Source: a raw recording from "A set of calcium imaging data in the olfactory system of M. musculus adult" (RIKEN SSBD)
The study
The authors use two-photon GCaMP imaging in living adult mice to record olfactory sensory neurons, their axon terminals in olfactory bulb glomeruli, and mitral/tufted (M/T) cells, comparing activity during nasal airflow and during odors at several dilutions.

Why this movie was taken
It is one trial of a concentration series with amyl acetate and ethyl hexanoate. The mouse is tracheotomized and sniffing is artificial, one cycle per 0.6 s (inferred). GCaMP3 (brighter when calcium rises) is in M/T cells, probably dendrites in glomeruli (inferred). Odor: amyl acetate 1:8100 (from the file label). Stimulus times were not recorded; onset near 55 s is inferred from signal timing in sampled trials of the series. Both panels show the same 509 x 24 µm strip, 0.66 µm per pixel. Top: fluorescence, lightly smoothed. Bottom: dF/F against the mean of 48-53 s, 4 µm blur: black no change, red +30%, yellow +80%, white +150% or more, blue -25%, cyan -50%. 207 frames, 0.106 s apart, each the mean of 3 scans, cover 48.0-69.8 s of a 73 s recording. No motion or bleaching correction, so movement or drift can appear as dF/F.

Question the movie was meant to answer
Does M/T calcium change with artificial sniffing or this odor dilution, and if so where along the strip and when?

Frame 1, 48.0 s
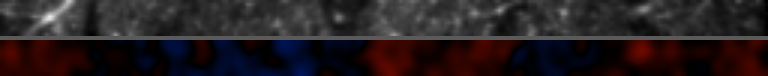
Mitral and tufted (M/T) cells, the output neurons of the olfactory bulb, are at rest between odors here, with GCaMP3 probably reporting calcium in their glomerular dendrites. The strip appears to cross several glomeruli: finely grained patches look like tangled dendritic tufts, darker gaps between them could be glomerular borders or blood vessels, and the bright oblique process near one end is probably a dendrite.

In each glomerulus, sensory axons sharing one receptor type release glutamate onto these tufts, while local interneurons can inhibit both sides. Other work shows that airflow alone can drive some sensory neurons mechanically, so M/T cells may follow the sniff without odor. Tracheotomy separates nasal airflow from breathing, letting the experimenter set that rhythm. The trial asks what a weak amyl acetate stimulus, 1:8100, adds.

About 7 s before the inferred odor onset, calcium is only slightly uneven: one broad patch and the end with the bright process sit modestly above their 48-53 s means, while the patch between them dips slightly below. Neighboring glomeruli could be at different sniff phases, but noise or small tissue movement could look the same, and one frame cannot show a rhythm.

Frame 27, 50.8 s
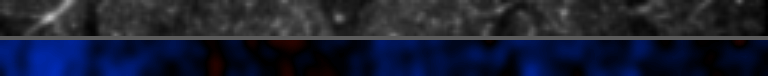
Before odor, M/T dendrites all along the strip rise and fall in calcium once per inferred sniff, and the glomerular patches do so nearly together. GCaMP3 dips across most of the strip at 48.4, 49.0, 49.5, 50.1-50.2 and 50.8 s and recovers between, swinging about 5-10% around its local mean. The far end, opposite the bright process, leads the broad patch by only about 0.1 s.

A repeat this regular at 0.6 s makes pure noise less likely than I first allowed. Each airflow pulse probably excites mechanically sensitive sensory axons; in other work airflow alone drives about half of glomeruli (PMC13116878). Receptor type could set the far end's small lead.

Slower drifts lie on top: the patch before the central gap starts about 5-10% below its mean and peaks above 10% at 50.4 s, so its early contrast with the broad patch was a slow change, not a different sniff phase. Structures hold their lateral positions, but slight focus shifts could add to the shared dips. There is no sustained change.

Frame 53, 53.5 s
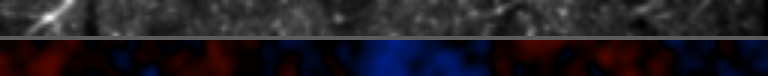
M/T dendrites keep following the inferred sniff, with modest calcium peaks every 0.6 s and no sustained response, as expected before the inferred odor onset near 55 s. Calcium is high across most of the strip at 51.1, 51.7, 52.2 and 52.9 s and low at 51.4, 51.9, 52.6 and 53.2 s.

Four further cycles on the same schedule make airflow pacing much firmer. The patches stay nearly in phase, so any glomerulus-specific timing before odor is small.

The size of each response is less constant than its timing. The broad patch slides downward after 53 s and stays about 5-10% below its mean through the next expected peak at 53.4 s, while the bright-process end still rises. Varying sensory input or local inhibition could change one glomerulus's answer between sniffs, but slow focus drift remains possible.

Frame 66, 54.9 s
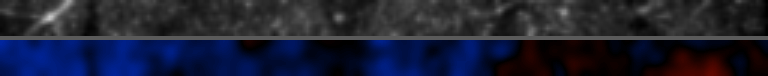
M/T dendrites still show only modest, sniff-timed fluctuations up to the inferred odor onset, with no sustained response. Most of the strip is low at 53.7, 54.3 and 54.9 s and recovers near 54.0 and 54.6-54.7 s, again 0.6 s apart. The broad patch and the tissue past it rise at 54.7 s, but the broad patch is low again at 54.9 s. A small area near the far end is raised then, too briefly to call an odor response.

The shared falls are small, roughly 10-15% from peak to trough, so calcium can account for them even through an indicator as slow as GCaMP3. The structures keep their lateral positions within a fraction of a micrometer. Axial movement locked to airflow could still contribute, and this recording cannot measure it.

The bright-process end and the patch beside it sink slowly through this interval, the latter staying below its mean throughout. Weak inhibition or slow drift could explain that.

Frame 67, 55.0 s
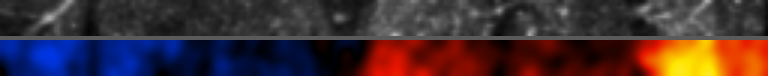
M/T dendrites at the far end of the strip, opposite the bright process, have begun a calcium rise far larger than any earlier fluctuation, probably the first odor response. Within about 0.1 s GCaMP3 there climbs from slightly raised to roughly 80% above its mean, and a thin process, probably a dendrite, brightens into view. The small raised area I set aside at 54.9 s now looks like the start of this rise.

So fast a start suggests that many sensory axons of one receptor type released glamate together, probably as an inhalation delivered amyl acetate. The broad patch beyond the central gap rises more weakly, to about 30%, perhaps through less sensitive receptors. Its sharp edge at the gap fits a glomerular border. Tissue before the gap stays at or below its mean, but it was already low, so this is not yet evidence of odor-driven inhibition. Uneven focus shift could contribute; persistence would favor calcium.

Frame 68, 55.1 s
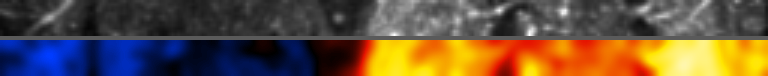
The odor response is now strong in M/T dendrites all the way from the central gap to the far end. In about 0.1 s, GCaMP3 in the broad patch climbs from roughly 20-30% to 70-80% above its mean, the far end passes 100%, and the tissue between them goes from near baseline to about 50%. So my reading of the broad patch as a weaker responder was premature; it may mainly have been later.

The far end also led the other patches by about 0.1 s in each sniff before odor, so part of its lead now may be that intrinsic timing. Better-matched receptors could add to it by firing sooner and releasing more glutamate, with external tufted cells probably amplifying the rise. Out-of-focus light from active neighbors could also add to the in-between rise.

Structures hold position and the rise stops sharply at the gap, so focus shift is now an unlikely main cause. Tissue before the gap shows no excitation, and the bright-process end has sunk to about 16% below its mean, just past its deepest pre-odor trough.

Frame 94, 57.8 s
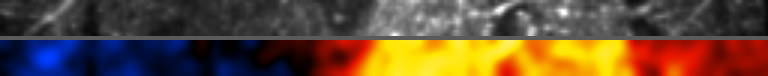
The responding M/T dendrites now separate into a transient and a sustained response, with every inferred sniff visible as a step on both. The far end reaches at least 150% near 55.5 s, then declines as a staircase, each sniff peak lower than the last, to roughly 30% by the trough at 57.8 s. The broad patch and the tissue between them peak near 125-130% at 55.7-55.8 s and swing by about 25-40 points per sniff. The broad patch's later peaks stay near 120%; the tissue between, sharply bounded from the far end, eases to about 108%. It probably belongs to a separate glomerulus.

Receptor adaptation or presynaptic inhibition could fade the far end while its neighbors stay active. Other work found that adapting M/T calcium closely tracks glutamate input (PMC8059884).

At the bright-process end, calcium misses its next sniff peak and falls to about 22% below its mean at 55.5 s; the patch beside it holds near -12% with little rhythm. This onset-locked fall looks like suppression or lost sensory drive. It also occurs with ethyl hexanoate in companion trials, so it is not specific to amyl acetate, and changed airflow could cause it.

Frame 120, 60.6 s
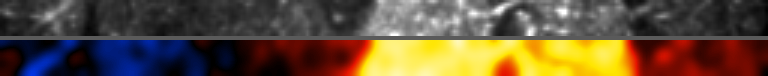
The two sustained glomerular areas keep their M/T dendrites active more than 5 s after the inferred odor onset, while the far end's response has nearly ended. GCaMP3 in both peaks with every inferred sniff, at 58.2, 58.8, 59.3, 60.0 and 60.6 s, and falls about 30-40 points between. The broad patch barely fades, its peaks easing from about 115% to 107%; the tissue next to it fades faster, from about 102% to 84%. At the far end the peaks shrink from about 60% to under 20%, with troughs near baseline by 59.6 and 60.3 s.

Each inhalation probably renews receptor drive, on top of sustained glutamate input in the middle areas and adaptation or presynaptic inhibition at the far end.

The bright-process end stays about 10% below its mean on average, keeping its sniff swings, and the patch beside it stays equally low with almost no rhythm. A depression lasting this long is more than a sniff-locked movement, so sustained suppression or reduced airflow drive is likely there, though focus drift is not excluded.

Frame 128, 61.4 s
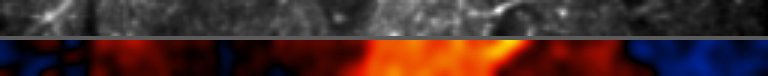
The two sustained areas now part ways: M/T dendrites between the broad patch and the far end lose most of their calcium signal, while the broad patch declines less. GCaMP3 in the former falls from about 85% to 13% above its mean in 0.8 s, as two steps around a brief plateau at 60.9-61.1 s where its next sniff peak should have been. The broad patch still answers that sniff, reaching about 90% at 61.1 s, then drops to about 50%. Their sharp oblique border supports separate glomeruli.

The missing peak suggests that odor delivery ended near 61 s, with the remaining odor driving the broad patch once more. The far end drops below its mean, possibly post-odor suppression.

Tissue before the gap, depressed since odor onset, jumps at the same moment: the bright-process end goes from -14% to +15% and the patch beside it from -12% to +22% by 61.2 s, higher than any pre-odor peak. That fits release from suppression, perhaps with rebound. A rise near 61 s also follows ethyl hexanoate in companion trials, so it marks the stimulus ending, by odor offset or changed airflow.

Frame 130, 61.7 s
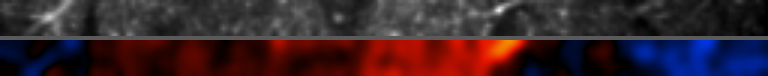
M/T dendrites in the broad patch now follow their neighbor into decline: GCaMP3 falls from roughly 50% to 20% above its mean in about 0.2 s. The tissue between it and the far end drops to around baseline, and the far end sinks further below its mean. My suggestion that lingering odor was still driving the broad patch now fits only a brief extension, since its input seems to be ending too.

Halving this fast is quick for GCaMP3 clearance alone, unless the dendrites' true resting level lies below their pre-odor mean, where airflow had kept them partly active.

Tissue before the gap dips at 61.5 s and brightens slightly at 61.7 s while the broad patch keeps falling, so uniform movement is unlikely. The swing itself is small, but it rides on a higher level: the patch beside the bright-process end now stays above its mean, after about 10% below it throughout the odor. Its suppression, or lost drive, has lifted.

The bright process at the oblique border holds near 50%. Probably a dendrite, it may clear calcium more slowly or still receive input.

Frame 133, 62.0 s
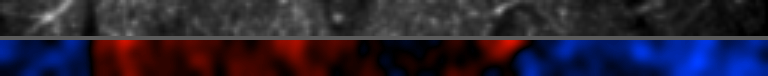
The broad patch's M/T dendrites have now lost almost all of their odor response: GCaMP3 falls from about 20% above its mean to near baseline by 62.0 s. The dendrite-like process at the oblique border drops from about 50% to 20%, so slower calcium clearance or a brief delay now fits better than continued input.

The tissue between the broad patch and the far end joins the far end below its mean. The far end has slid smoothly from about -2% at 61.1 s to -18%, skipping the rise that each sniff had produced until 60.5 s. Loss of sniff-driven input therefore fits better than a sniff trough. Adapted or presynaptically inhibited sensory axons could explain it, as could inhibition of the M/T cells or their own potassium currents.

Tissue before the gap instead rises modestly, highest at 61.9 s, about one inferred sniff after its rise at 61.1-61.3 s. Airflow-paced activity has returned there, on a higher level than during the odor. The bright-process end is low again, so recovery differs along the strip.

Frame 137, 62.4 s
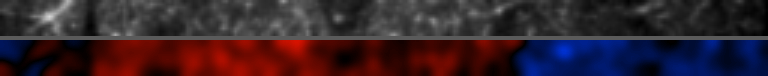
M/T dendrites outside the suppressed region are again following airflow now that the odor response is ending. Tissue before the central gap sinks toward its mean at 62.1-62.2 s, then climbs to about 15% above it by 62.4 s, starting in the part nearer the central gap. The trough and rise each follow similar states at 61.5 and 61.9 s by roughly one inferred sniff, and the broad patch shows a weaker rise, so returning sniff drive fits better than leftover odor.

The far end takes its first sniff-timed upswing since 60.5 s, from about 18% to 7% below its mean, so airflow is starting to reach it again while its overall level is still depressed. The glomerulus beyond the oblique border stays about 10% below its mean and shows no sniff rise at all. Post-odor suppression could silence it, though slow drift remains possible.

The bright-process end falls furthest at 62.1-62.2 s, then returns to near its mean by 62.4 s, an ordinary sniff swing like those before odor.

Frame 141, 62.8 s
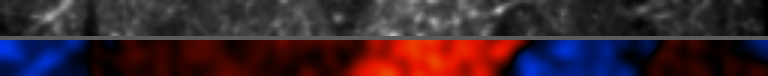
M/T dendrites in the broad patch become active again after nearly losing their odor response. GCaMP3 there stays about 10-15% above its mean until 62.6 s, then climbs to roughly 30% by 62.8 s, more than the usual pre-odor swings. Over the same interval, tissue before the central gap fades to near baseline, and the bright-process end drops well below its mean. These opposite changes argue against one uniform focus shift.

The broad patch's rise follows the rise before the gap by about 0.3 s, half an inferred sniff. Before odor these patches peaked together, so this timing is new and cannot be a fixed property of the glomerulus. Lingering odor or rebound from inhibition could drive activity at a different part of the sniff. My statement at 61.7 s that its input was ending was therefore too final.

Beyond the oblique border, the adjoining glomerulus remains below its mean, consistent with continuing suppression or drift. The far end instead rises slightly above its mean within the last 0.1 s, on the next expected sniff, so any suppression there may be lifting.

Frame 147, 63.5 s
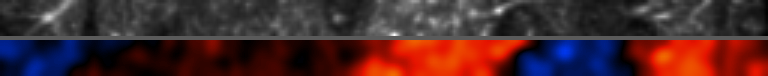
M/T dendrites at the far end now fire in sharp, sniff-timed bursts, so the suppression I suspected there is lifting. GCaMP3 jumps from near baseline to about 25-30% above its mean at 62.9 s, fades by 63.2 s, then jumps to about 40% at 63.5 s, one inferred sniff later. The bursts keep the far end's pre-odor sniff phase, which favors synchronized sensory input. Receptor neurons may be recovering from adaptation, driven by airflow or residual odor.

The broad patch never returns to its mean: it eases at 63.1 s and climbs to roughly 35-40% by 63.3 s, again about half a sniff after tissue before the gap. This repeats its new timing. With ethyl hexanoate in companion trials the broad patch keeps its ordinary phase, so the shift probably follows amyl acetate exposure, perhaps through residual odor or altered inhibition.

The glomerulus beyond the oblique border stays low and barely modulated, consistent with continued suppression or drift. The bright-process end partly recovers at 62.9-63.0 s and again near 63.5 s, its usual sniff phase.

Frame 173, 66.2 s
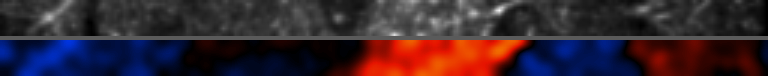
M/T dendrites in the broad patch settle into a second, weaker plateau, while the far end fires a burst on every inferred sniff. GCaMP3 in the patch averages about 33% above its mean and swings between roughly 25% and 45% each cycle. Residual odor, or glutamate recycled between external tufted and M/T dendrites, could sustain this. It began abruptly after near-baseline signal at 62.0 s, so slow drift alone fits poorly.

The far end peaks at 63.6, 64.1, 64.7, 65.3 and 65.9 s. The bursts grow to about 50% at 64.1-64.7 s, then shrink to 32% by 65.9 s, and the trough at 66.2 s is near 10%. The sniff sets their timing, while changing receptor or synaptic drive probably sets their size. The broad patch peaks about half a sniff away from them.

The glomerulus beyond the oblique border stays about 10% below its mean with almost no sniff modulation, although its neighbors pulse on both sides. That favors loss of activity over shared movement, though a lasting focus offset is possible. Tissue beside the bright-process end keeps sniff swings but settles lower after 65 s.

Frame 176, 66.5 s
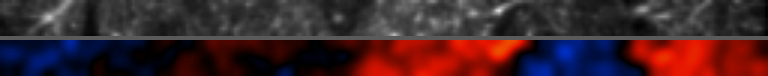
M/T dendrites at the far end fire another burst on schedule: GCaMP3 stays near 10% above its mean until 66.3 s, then climbs through about 20% to about 30% by 66.5 s. It comes one inferred sniff after the burst at 65.9 s and continues an unbroken series since 62.9 s, so burst timing is sniff-locked while its size varies between cycles. Receptor neurons could be answering airflow, residual odor or both.

The broad patch moves the opposite way, easing from roughly 37% to 22% by 66.5 s, which fits its shifted timing within the sniff and argues against a uniform focus shift. It has eased like this in each recent cycle, so this need not mean that its plateau is ending.

The glomerulus beyond the oblique border stays low and unmodulated between these two active areas. The bright-process end dips at 66.3-66.4 s and partly recovers with the far end, as it has in most cycles, so shared airflow drive or a small movement could link them.

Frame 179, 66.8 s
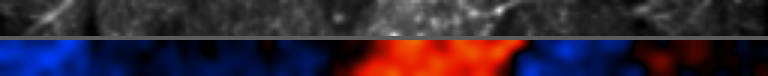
M/T dendrites at the far end lose their burst almost as quickly as they gained it, while the broad patch regains calcium. GCaMP3 at the far end falls steadily from about 30% above its mean at 66.5 s to about 5% by 66.8 s, as it did after the 62.9 s burst. Its input is therefore probably a brief volley of sensory glutamate rather than renewed sustained drive.

The broad patch bottoms near 66.6 s, then climbs to about 35% by 66.8 s, so its easing at 66.5 s was a dip within the plateau. This rise follows the far-end burst by roughly half an inferred sniff and comes about six sniffs after the rise at 63.3 s. Because the two areas peaked within about 0.1 s of each other before odor, receptor latency alone cannot set this interval; residual odor or altered local inhibition may shift the broad patch.

Tissue before the gap and the bright-process end sink alongside the far end, at their usual sniff phase. Airflow-linked movement may add to the fade, but not uniformly, since the broad patch rises. The glomerulus beyond the oblique border stays low and unchanged.

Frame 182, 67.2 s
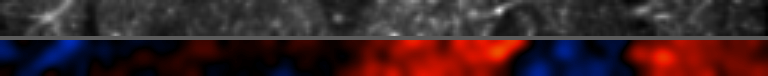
M/T dendrites at the far end fire another burst one inferred sniff after the last. GCaMP3 there stays near 5% above its mean at 66.9 s, jumps to about 20% by 67.0 s and holds near 20-30% at 67.2 s. This extends a series that has followed every sniff since 62.9 s and has been weakening since about 64.5 s. Each airflow pulse probably releases a fresh glutamate volley from receptor axons, with or without residual odor.

The broad patch eases from nearly 40% to about 20% as the far end rises, repeating the alternation seen at 66.5 s, so its shifted timing still holds.

Tissue before the gap climbs from slightly below its mean to around or just above it. The bright-process end also recovers at 67.0-67.2 s, but the process itself remains low along its length. That could be a small focus offset. The glomerulus beyond the oblique border stays below its mean, though slightly less so.

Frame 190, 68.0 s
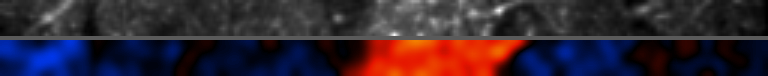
M/T dendrites at the far end answer the next inferred sniff more weakly again, so each airflow pulse still drives them with less effect. GCaMP3 there falls from about 20-30% above its mean at 67.2 s to near baseline by 67.5 s, climbs to about 16% at 67.7 s, and is back at baseline by 68.0 s. Peaks and troughs have both sunk over the last several sniffs, perhaps because residual odor is clearing or receptors are adapting, though slow drift could lower both.

The broad patch again alternates with it: it dips to roughly 15% at 67.7 s, then climbs to about 35-40% by 68.0 s, half an inferred sniff after the burst. This supports its shifted timing within the sniff, on a plateau that persists but has lower troughs than at 64-66 s.

Tissue before the gap and the bright-process end fall and partly recover near the far end's phase, as they did before odor. Lateral positions stay fixed and the broad patch moves oppositely, so one shared movement cannot produce the pattern. The glomerulus beyond the oblique border stays low, so the slight easing I noted at 67.2 s was not a recovery.

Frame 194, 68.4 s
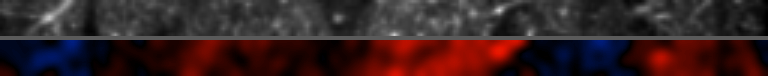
M/T dendrites at the far end answer another successive inferred sniff, so airflow still drives them late in the recording. GCaMP3 there is near baseline at 68.1 s, jumps at 68.2 s and peaks at 68.3 s at roughly 15-20% above its mean, a little higher over a short bright process that is probably a dendrite. It is already easing by 68.4 s. The peak matches the one at 67.7 s but is only about a third of those near 64.5 s, so the overall decline continues even though this step is level.

The broad patch again moves oppositely, near 38% at 68.1 s and easing to roughly 18% by 68.4 s. Tissue before the gap climbs from just below its mean to about 5% above, slightly later than the far end. These opposed changes fit different sensory timing or local inhibition better than one shared movement.

The bright-process end and the glomerulus beyond the oblique border also recover partly, but remain mostly below their means, so a small focus shift may still contribute.

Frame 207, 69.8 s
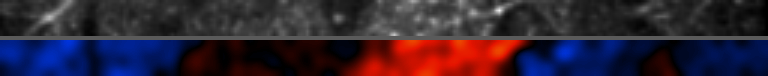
M/T dendrites in the broad patch keep a fading second plateau to the end of the recording, while the far end's sniff responses dwindle. GCaMP3 in the patch peaks near 30% at 68.6-68.7 and 69.3 s and dips to about 15% at 69.1 and 69.6 s, below its 25-45% range at 64-66 s. The far end alternates with it, raised only about 12-14% at 69.0 and 69.5 s and near or below its mean between. Fading residual odor or recovery from its after-effects could lower both, though drift may add.

Before the gap, only the part nearer the gap clearly rises at 69.6 s, and it barely rose at 68.8 s, so not every sniff excites it equally.

The glomerulus beyond the oblique border stays about 5-10% low with a fixed pattern. It also ends low after the stronger 1:900 amyl acetate trial but not after ethyl hexanoate, which favors an after-effect of its own response over focus offset. The plateau and bursts likewise follow amyl acetate only, so airflow alone cannot explain them. The clearest odor response is the one from 55 to about 62 s.

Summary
Sensory axons carrying one receptor type excite the mitral and tufted (M/T) dendrites of a glomerulus, while local interneurons shape that drive. Before odor (48-54.9 s), M/T calcium rose and fell by about 5-10% every 0.6 s along the whole strip, nearly in step. From about 54.9-55.0 s, dendrites from the central gap to the far end responded strongly, with sniff peaks throughout. The far end reached at least 150% near 55.5 s and was almost back to baseline by 59.6 s, probably through adaptation or presynaptic inhibition. The broad patch and the area beyond its oblique border peaked near 125-130%, and at 60.6 s still reached about 107% and 84%. Both lost their signal by 62.0 s, probably because the odor ended near 61 s. Tissue at and beside the bright-process end did the opposite: it sank about 10-20% below its mean at onset, stayed low, then jumped to 15-22% above it at 61.2 s. Afterward the area beyond the border stayed about 10% low, the broad patch rose to a slowly fading plateau of about 15-45%, and the far end burst on every sniff from 62.9 s, peaking near 50% at 64.1-64.7 s and then weakening.

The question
The movie answers largely yes. Sniff-linked change is clear: all the glomerular patches show a 0.6 s rhythm before odor, though no airflow record is included and axial movement could add to it. M/T calcium rises by a large amount at the expected odor time, but only between the central gap and the far end. The frames at 55.0-55.1 s show the onset, 55.5-60.6 s the differing time courses, and 61-62 s the loss. Tissue nearer the bright process is depressed over the same period. Companion ethyl hexanoate trials lack the large excitation at onset but share the depression and the rise near 61 s, so the excitation depends on the odor, while the depression could be broad odor-evoked suppression or a change in airflow. Onset was inferred from signal timing, so latency cannot be measured, and there is no blank-air trial.

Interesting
First, neighboring areas with similarly strong responses differ in duration: the far end fades while odor probably continues. This could reflect receptor adaptation or presynaptic inhibition. I am confident of the difference, not its cause. In other work, M/T calcium time courses closely followed glutamate input (PMC8059884), so imaging glutamate or the sensory axon terminals, then blocking GABA-B receptors, would help separate them.

Second, the broad patch changes its sniff timing. Before odor it peaks within about 0.1 s of the far end; after 62.8 s it peaks about half a sniff away, while the other sniff-paced patches keep their phase. The same shift follows amyl acetate 1:900 but not ethyl hexanoate. I am confident of the shift. Residual odor acting on a different part of the sniff, or altered inhibition, could cause it; airflow-triggered averages and odor-concentration monitoring would test this.

Third, after 62 s the broad patch regains activity while the area across the oblique border stays about 10% low and almost loses its sniff rhythm. At 1:900 that area stays active for about 4 s longer, then also ends low; after ethyl hexanoate it does not. This favors an after-effect of its own response, such as lasting suppression, over focus offset. I am fairly sure of that, but a calcium-insensitive reference dye and blank-air trials would be needed to settle it.

